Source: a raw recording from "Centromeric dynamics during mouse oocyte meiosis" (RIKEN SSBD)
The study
Confocal time-lapses of mouse oocytes in meiosis, covering SUMO, PIAS ligases, Sgo2 and PP2A at centromeres, and centromeric cohesion.

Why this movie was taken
It is one of many recordings in a collection following SUMO-pathway and centromere proteins; nobody chose it for what it shows, and it may be uneventful. The oocyte expresses a construct known only from its folder name, UBC9, the SUMO-conjugating enzyme. Green is probably tagged UBC9; magenta is not named for this set and is probably H2B-mCherry (chromosomes). No treatment is stated. It is one of two recordings in its session, probably consecutive parts. There are 15 frames, about 9.41 min apart, from 0 to 131.7 min; time zero is the start of the recording and the meiotic stage then is not recorded. Each frame is a maximum projection of 10 planes 2.7 µm apart, so depth is lost. The field is 30 µm (0.085 µm per pixel), only part of an oocyte. Jumps of the whole field are probably re-centring. Images are smoothed, gamma 0.8, with one fixed contrast per channel; a weak channel can show mostly background, and bleaching is uncorrected.

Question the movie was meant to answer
Where is the green signal relative to the chromosomes, and does either change over the recording?

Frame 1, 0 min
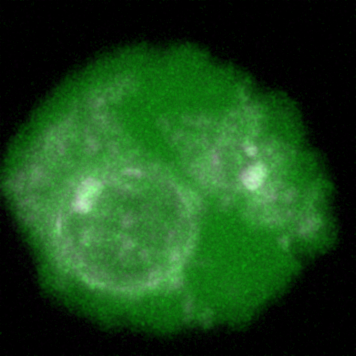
The subject is probably a fully grown mouse oocyte arrested in prophase I. Its nucleus, the germinal vesicle, nearly fills the field: the lit body is about 28 by 24 µm, right for a germinal vesicle and far too small for the whole oocyte (about 75 µm). UBC9 is the only E2 enzyme for SUMO. It takes SUMO from the E1 and, often with ligases such as PIAS proteins, attaches it to nuclear and chromosomal substrates. When arrest ends, CDK1 activity dismantles the nuclear envelope and the bivalents condense and join a spindle. The recording can show whether UBC9 stays with chromatin through such changes.

For now the nucleus appears intact. The presumed UBC9 signal fills the nucleoplasm and falls off sharply at a slightly uneven border, beyond which the cytoplasm is dark at this contrast, as expected for a protein held in the nucleus. Chromatin, probably marked by H2B, forms a rim around a nucleolus about 12 µm wide, but much of it still spreads through the nucleus as a diffuse veil. In other work a nucleolar rim with dispersed chromatin and large chromocentres marks an intermediate configuration, between the non-surrounded and fully surrounded nucleolus states (PMC10380668). UBC9 is about 1.5 times brighter along this chromatin than in open nucleoplasm. It is strongest at two compact masses, one that overlaps the nucleolar rim in projection and one apart from it, probably chromocentres of clustered pericentromeric heterochromatin. No separate condensed bivalents are visible.

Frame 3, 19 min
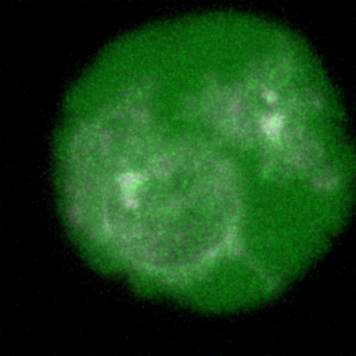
The oocyte is still holding its germinal vesicle closed, with no sign of meiotic resumption: UBC9 stays inside a sharp border and the cytoplasm remains dark. The envelope is flexible, though. Its ruffled outline becomes smoother and rounder, going from about 27.5 by 24 µm to nearly circular, with a new indentation beside the nucleolus. In other mouse oocytes, actin-driven stirring of the cytoplasm agitates the nucleus while microtubules mostly damp it (PMC9424315), which probably explains this too.

The nucleolus and both presumed chromocentres appear to turn together by roughly 15–20°, essentially all of it in the first 9 min, suggesting rotation of the nucleus or whole oocyte rather than chromatin rearrangement. UBC9 remains enriched on both masses, and the chromatin as a whole keeps about 1.5 times the nucleoplasmic signal. Brief brightening of the nucleolar mass at 9 min is matched by its H2B and does not last, so is not evidence of recruitment. The rim is less distinct on one side, possibly from a shift in focus or tilt.

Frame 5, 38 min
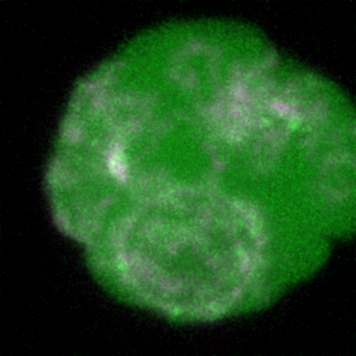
The germinal vesicle is still closed at 38 min, because nucleoplasmic UBC9 is undiminished inside a clear border, but its chromatin is now reorganising and giving up some of its UBC9. At 28 min the diffuse veil is much as before; by 38 min it has resolved into threads and loops that occupy more of the nucleus, several along its edge. This is probably early chromosome condensation ahead of meiotic resumption. Over the same step chromatin falls from about 1.5 to 1.3 times the nucleoplasmic UBC9, and its densest parts lose about a quarter of their signal. Release of bound UBC9 would do this, although unpacking of the chromocentres would also dilute it in projection.

The envelope keeps changing shape. The nucleus is oval at 28 min, no more so than at 0 min, and by 38 min broad clefts divide its outline into lobes. These are under 1 µm deep, like the earlier indentations, so they do not by themselves show a weakening envelope.

The nucleolus shifts toward the envelope while the mass near it moves clear of the rim, from about 4 to 10 µm from the nucleolar centre. Its earlier place on the rim may have been projection overlap, though true detachment is possible. The other mass loses its compact shape, and small UBC9 foci lie beside chromatin and along the nucleolar rim; movement between channel exposures could also separate the signals.

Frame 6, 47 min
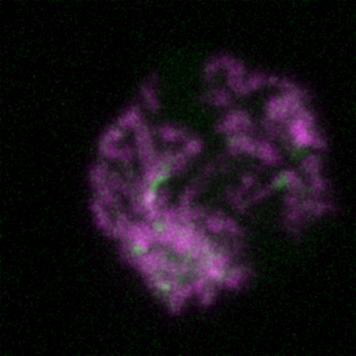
The germinal vesicle has broken down, so the oocyte has resumed meiosis. UBC9's sharp nuclear border is lost and its nucleoplasmic signal falls about elevenfold within one 9 min interval, leaving a faint haze that still fills roughly the former nuclear space. Bleaching would not act so abruptly. The free pool has probably escaped through a permeable envelope, and a cytoplasm roughly 20 times larger would dilute it almost to darkness. The chromatin threads at 38 min now look like late preparation for this.

Chromatin has condensed into thick, looping strands, many still following the former nuclear periphery, and its spread has shrunk to about 21–22 µm. The round nucleolus is gone and chromatin crowds its former site, consistent with CDK1-driven nucleolar disassembly.

A UBC9 fraction resists dispersal, and most of it is on the chromosomes. The strands keep roughly 30% of the chromatin signal of 38 min, about four times the haze between them, and denser chromatin carries more. Retention is uneven: the mass at the former nucleolar site holds more than the group across the gap. The brightest spots are several foci in that mass and a curved streak 3–4 µm long that runs from beside a presumed chromocentre onto it. UBC9 therefore probably leaves in two steps, a free pool at once and a chromatin-bound pool more slowly. Centromeric identity of the foci is unproven.

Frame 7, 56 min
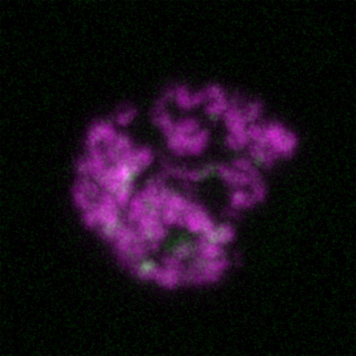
The oocyte's chromosomes draw together after envelope breakdown. The chromatin now spans about 18–20 µm, down from 21–22 µm, the area it encloses falls by about a quarter, and the large gap between the two main groups partly closes. Its strands are thicker and brighter, as expected if condensation concentrates H2B, although greater overlap in projection would add to this. Individual bivalents still cannot be separated. Human and pig oocytes use actin to pull chromosomes into a compact cluster at this point, but mouse oocytes are reported to build a spindle quickly without such a cluster (PMC10014578). Shortening of the chromosomes and collapse of the nuclear space are therefore likelier causes here; neither actin nor microtubules are labelled.

UBC9 still coats the chromosomes but is declining: its mean signal on them falls by about a third and the haze between strands thins further. The curved streak is no longer separate. A focus of similar peak brightness now lies on the bright chromatin mass it bordered, probably the same pool seen from another angle. A few other foci persist just as brightly. A faint 2–3 µm patch occupies a chromatin-ringed gap; it could be nucleolar remnant or trapped nucleoplasm, so the remaining UBC9 need not all be chromosomal.

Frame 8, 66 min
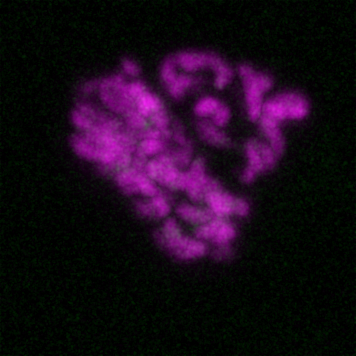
The oocyte's chromosomes are resolving into separate bodies as condensation continues, about 20 to 30 min after envelope breakdown. The looser group now contains smooth, sharp-edged pieces about 1.5–2 µm thick, including a C-shaped one and a small hook, probably single bivalents or small clusters. The strand that linked this group to the main mass is no longer visible. The main mass has changed from an arc around a gap into an elongated band, although rotation in depth could contribute.

Gathering has not continued: the chromatin still spans roughly 18–20 µm, so the earlier contraction has at least paused. Compaction within chromosomes is therefore outpacing congression, and nothing here indicates a metaphase plate.

UBC9 falls by half on the chromosomes, and its bright foci, which held at 56 min, are lost. What remains is not background: a dim, fairly even coat still outlines the chromosomes at four to five times the surrounding cytoplasm, strongest on the main mass, with no paired, centromere-like pattern. The patch in the chromatin-ringed gap is reduced to a trace as the gap narrows, which suits dispersing nucleolar remnant or trapped nucleoplasm. H2B does not dim and the cytoplasmic signal does not fall, so loss from chromatin explains this better than bleaching.

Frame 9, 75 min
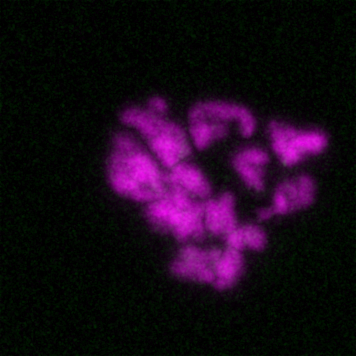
The oocyte's chromosomes are still shortening and separating into discrete bodies, roughly 30 min after envelope breakdown. On the looser side, the strand linking the outer lobed body to the one below is gone, leaving a bright wedge and a separate round body. The hook and its dim tail have become one compact piece about 3 µm across, while the C-shaped body keeps its form. Dark clefts now split the main mass into blocks. Condensin-driven shortening probably reshapes the bodies. Their separation probably also needs microtubules, because in other mouse oocytes chromosomes stay clumped when early spindle assembly is disturbed (PMC4501430). Only about ten to twelve bodies can be told apart, whereas a mouse oocyte has 20 bivalents, so many must still be clustered or overlapping.

The whole set narrows, from about 20 × 18 to 19 × 16.5 µm, so gathering may have resumed, although shortening or tilt could account for it. No plate has formed.

UBC9 keeps leaving the chromosomes but has not gone: it still follows their outlines at about three times the surrounding cytoplasm, most clearly on the main mass and the lower bodies. The trace in the former gap is no longer distinct. A tiny spot at the wedge's edge stands out no more than patches elsewhere, so nothing looks centromeric.

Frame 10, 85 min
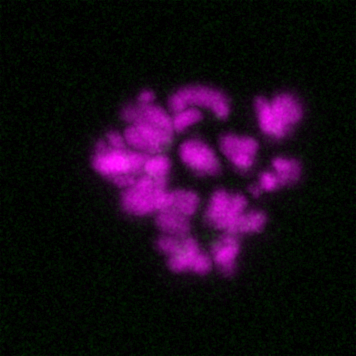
The oocyte is still freeing its chromosomes from one another, about 40 min after envelope breakdown. The main mass is loosening: an oval body about 3 µm long now stands alone in the central space, probably a block from the inner edge of that mass that moved roughly 2 µm relative to its neighbours. A fissure now marks off a short rod from the C-shaped body, and a gap opens among the lower bodies. About fourteen pieces can be distinguished, still fewer than 20 bivalents.

The set remains about 18 × 16.5 µm and encloses the same area, so separation is proceeding inside a nearly fixed volume, without clear congression or a plate. Continued compaction would open gaps this way. In other work, a microtubule mass separates mouse oocyte chromosomes within the first hour after breakdown (PMC4501430); the inward-moving oval gives no sign yet of a general outward push. The wedge's change to a heart shape could be simple rotation.

UBC9 declines more slowly now and still marks the chromosomes at a little over twice the surrounding cytoplasm. Its faint patches lie mainly on the main mass and the lowest body rather than at paired points, so no centromere-like pattern appears.

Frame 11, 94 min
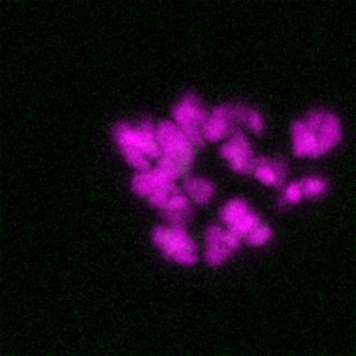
The oocyte's chromosome set turns as a loose group while it keeps individualising, about 50 min after envelope breakdown. Chromosomes on opposite sides move in opposite directions, consistent with a rotation of roughly 15° plus a small drift. Turning of the oocyte or flow of the surrounding cytoplasm probably explains most of this, so it should not be read as directed transport to a spindle.

Some rearrangement remains. The central oval body has probably moved 1–2 µm further from the main mass, toward the C-shaped body, and a dim block is separating from that mass's inner edge. The span is now about 19.5 × 15 µm, but much of this change could come from rotation, and no plate has formed.

The former hook piece now has a compact bright core, its outer neighbour resolves into two bright spots nearly 2 µm apart, and a groove crosses the heart-shaped body. The spots could be pericentromeric heterochromatin at bivalent ends, or chromosomes seen end-on. UBC9 still coats the set faintly, at about twice the surrounding cytoplasm. Its clearest patches lie on the inner side of the main mass and on the lowest body; the paired spots show no special enrichment.

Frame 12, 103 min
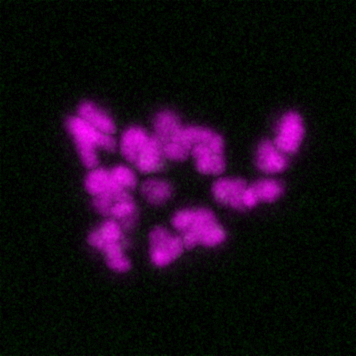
The oocyte is still pulling its clustered chromosomes apart, now about an hour after envelope breakdown. The main mass breaks along a new gap between its outer block, the oval body inside it and the block below, while the dim inner block now stands free in the central space. The heart-shaped body resolves into two ovals, so its earlier shape was probably overlapping chromosomes. About sixteen pieces can be told apart, closer to the 20 bivalents expected.

The set shifts bodily by about 3.5 µm, probably drift or re-centring, and turns perhaps another 5°. Contacts also change: the paired spots and their neighbour now form a chain, and the C-shaped body and central oval form an arch. The longest dimension grows from about 19.5 to 21 µm and most bodies now lie around a clearer centre, so the set has begun to spread. An early microtubule ball could produce this, and in other mouse oocytes a microtubule mass is needed to individualise chromosomes by this time (PMC4501430), but none is labelled here and no plate has formed.

UBC9 remains on the chromosomes at about twice the surrounding cytoplasm and outlines several of them. A slightly stronger patch keeps its place on the oval body at the main mass's inner edge in both frames, so it is probably a small bound remnant rather than noise.

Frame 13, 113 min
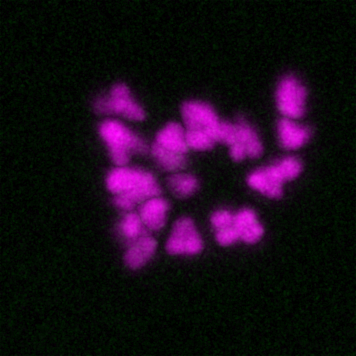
The oocyte's chromosomes keep coming apart into separate units, a little over an hour after envelope breakdown. The main mass gives way at both ends: its outer block splits into a dim triangular piece and a brighter wedge, and a round body becomes distinct lower down. The two lower bodies, touching before, now stand nearly 1 µm apart. About seventeen or eighteen pieces can be told apart, though depth overlap makes this approximate. One is now a four-lobed cross about 4.5 × 3 µm, either a bivalent with arms spread from a crossover or two bivalents side by side.

Most of the set shifts together by 2–3 µm, probably drift. The outer oval pair instead swings into line and moves about 3 µm relative to the rest, so some chromosomes shift independently. The span changes from about 20 × 15 to 19 × 17 µm and the area the set encloses grows by several percent, so the chromosomes are spreading slightly rather than congressing. The clear centre persists, so an early spindle there remains possible, but no plate has formed.

UBC9 still follows the chromosome outlines, now at less than twice the surrounding cytoplasm. The patch on the inner oval of the main mass is weaker but still detectable; no paired, centromere-like foci appear.

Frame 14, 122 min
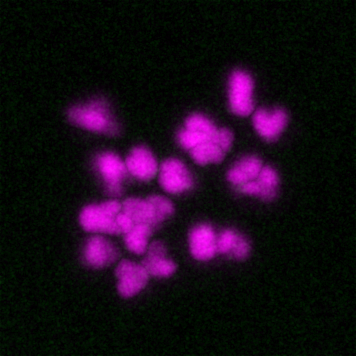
The oocyte's chromosome set is loosening and spreading about 80 minutes after envelope breakdown. A common shift of about 2.5 µm probably reflects drift, and the set also turns by roughly 10°. Beyond these, the lower cluster and the outer bodies on the far side move roughly 2–3 µm apart, and the area the set encloses grows by about 14%, while the chromosomes themselves cover no more of it. The span goes from about 19 × 17 to 19 × 20 µm, partly because the set's long axis has turned. Microtubules pushing chromosomes outward, as described in other mouse oocytes, could do this, but tilt could contribute. There is still no plate; in other mouse oocytes chromosomes begin to congress only about 2 h after breakdown (PMC4501430).

Individualisation continues. The four-lobed cross appears to have become a bright oval and a dimmer body in contact, which favours two neighbouring bivalents over the single-bivalent option. Three compact ovals now stand in a row near the centre, one perhaps previously hidden beneath its neighbour. Roughly 18–20 units can be guessed, close to the expected 20 bivalents, but some contacts tighten: the arch folds into one cluster about 4.5 µm across, and the dim inner body seems to join the lower mass.

UBC9 on the chromosomes is only about 1.6 times the surrounding cytoplasm, with no visible centromere enrichment.

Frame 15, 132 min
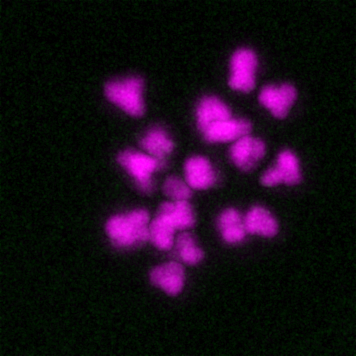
The oocyte's chromosome set keeps its spread while it turns and reshuffles, roughly 90 minutes after envelope breakdown. Beyond a shared shift of about 2.5 µm, probably drift, the set turns by about 10°. This turn accounts for most of the change in span from about 19 × 20 to 17 × 21 µm, because the area enclosed and the longest dimension, about 22 µm, hardly change. One isolated outer body moves about 2.5 µm nearer the outer rod, along the edge of the set rather than into it. Nothing here shows an elongating spindle, and no plate forms.

Contacts remain fluid. The folded cluster opens into two crossed bars, with a separate oval nearby from either it or the neighbouring lobed group, which is now V-shaped. The three-oval row breaks up. The dim inner body is distinct again, so its apparent joining at 122 min was temporary contact or overlap. The round lower-edge body is now hidden against its neighbour. About 18–20 units remain plausible.

UBC9 on the chromosomes has levelled off at about 1.6 times the surrounding cytoplasm; at this level leakage between channels could contribute. Over the recording, UBC9 fills the germinal vesicle with chromatin enrichment, loses its free pool at breakdown, then leaves the chromosomes over the following hour or more; no stable centromeric pool is detectable.

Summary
A prophase-arrested mouse oocyte keeps its chromatin and much of its SUMO machinery inside the germinal vesicle; on resumption, CDK1 is known to drive envelope breakdown and chromosome condensation. Here the presumed UBC9 filled a closed nucleus from 0 to 38 min, about 1.5 times brighter along chromatin and strongest on two probable chromocentres. The envelope fluctuated throughout. At 38 min the diffuse chromatin resolved into threads and its UBC9 enrichment dropped to about 1.3. Between 38 and 47 min the envelope became permeable: nucleoplasmic UBC9 fell about elevenfold, the nucleolus was gone and chromatin had become thick strands. The strands kept roughly 30% of their UBC9, including bright foci, then lost most of it over the next hour. The chromatin drew in from about 21–22 µm to 18–20 µm by 56 min and was most compact at 75–94 min. From 66 min the strands resolved into compact bodies, about ten to twelve at 75 min and 18–20 plausible units by 122–132 min, near the expected 20 bivalents. From 103 min the set spread again, to about 22 µm. No metaphase plate formed, as expected so soon after breakdown, so the recording probably ends in early prometaphase I.

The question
The movie answers this largely. If the channels are UBC9 and H2B, UBC9 is nucleoplasmic and enriched on chromatin at 0–38 min, and its free pool disperses abruptly at breakdown (38 to 47 min). The rest stays on the chromosomes: about four times the haze between strands at 47 min, four to five times the surrounding cytoplasm at 66 min, about twice at 94–103 min and about 1.6 times at 122–132 min. H2B does not dim and the faint cytoplasmic signal rises slowly, so this is loss from chromatin more than bleaching. A second oocyte from the same session shows the same decline. Foci at 47 and 56 min are gone by 66 min, and no paired centromeric pattern appears. Chromatin clearly changes from diffuse to strands (47 min) to separate bodies (103, 132 min). Whether the last residue is bound UBC9 or channel leakage is unresolved; ratios from contrast-adjusted images are approximate, depth is lost, there is no centromere marker, and marker identities are inferred.

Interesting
1. UBC9 left in two steps: the free pool within one 9 min interval, the chromosome-bound pool over about an hour. Foci and a curved streak beside a probable chromocentre were still bright at 56 min and lost by 66 min. Chromosomal UBC9 may be bound to SUMO substrates that are released or modified as CDK1 activity rises. The two steps are well supported, the cause is a guess. FRAP, catalytically inactive UBC9 and centromere and nucleolar markers would test this.

2. At 38 min, before any leakage, chromatin turned into threads and lost UBC9 relative to the nucleoplasm. Early condensation may displace UBC9, or chromocentres may simply unpack and look dimmer in projection. It rests on one frame. Faster full 3D imaging across breakdown, with CDK1 inhibited or released, would separate these.

3. Chromosomes first drew together, then separated and spread: the area enclosed by the set grew by about 30% between 94 and 122 min, often around a clear centre. The second oocyte spread even more. An early microtubule mass is the likeliest cause, since in other mouse oocytes disturbing it delays individualisation (PMC4501430), but microtubules are not labelled here. Tracking with labelled tubulin, with nocodazole or condensin depletion, would test this.

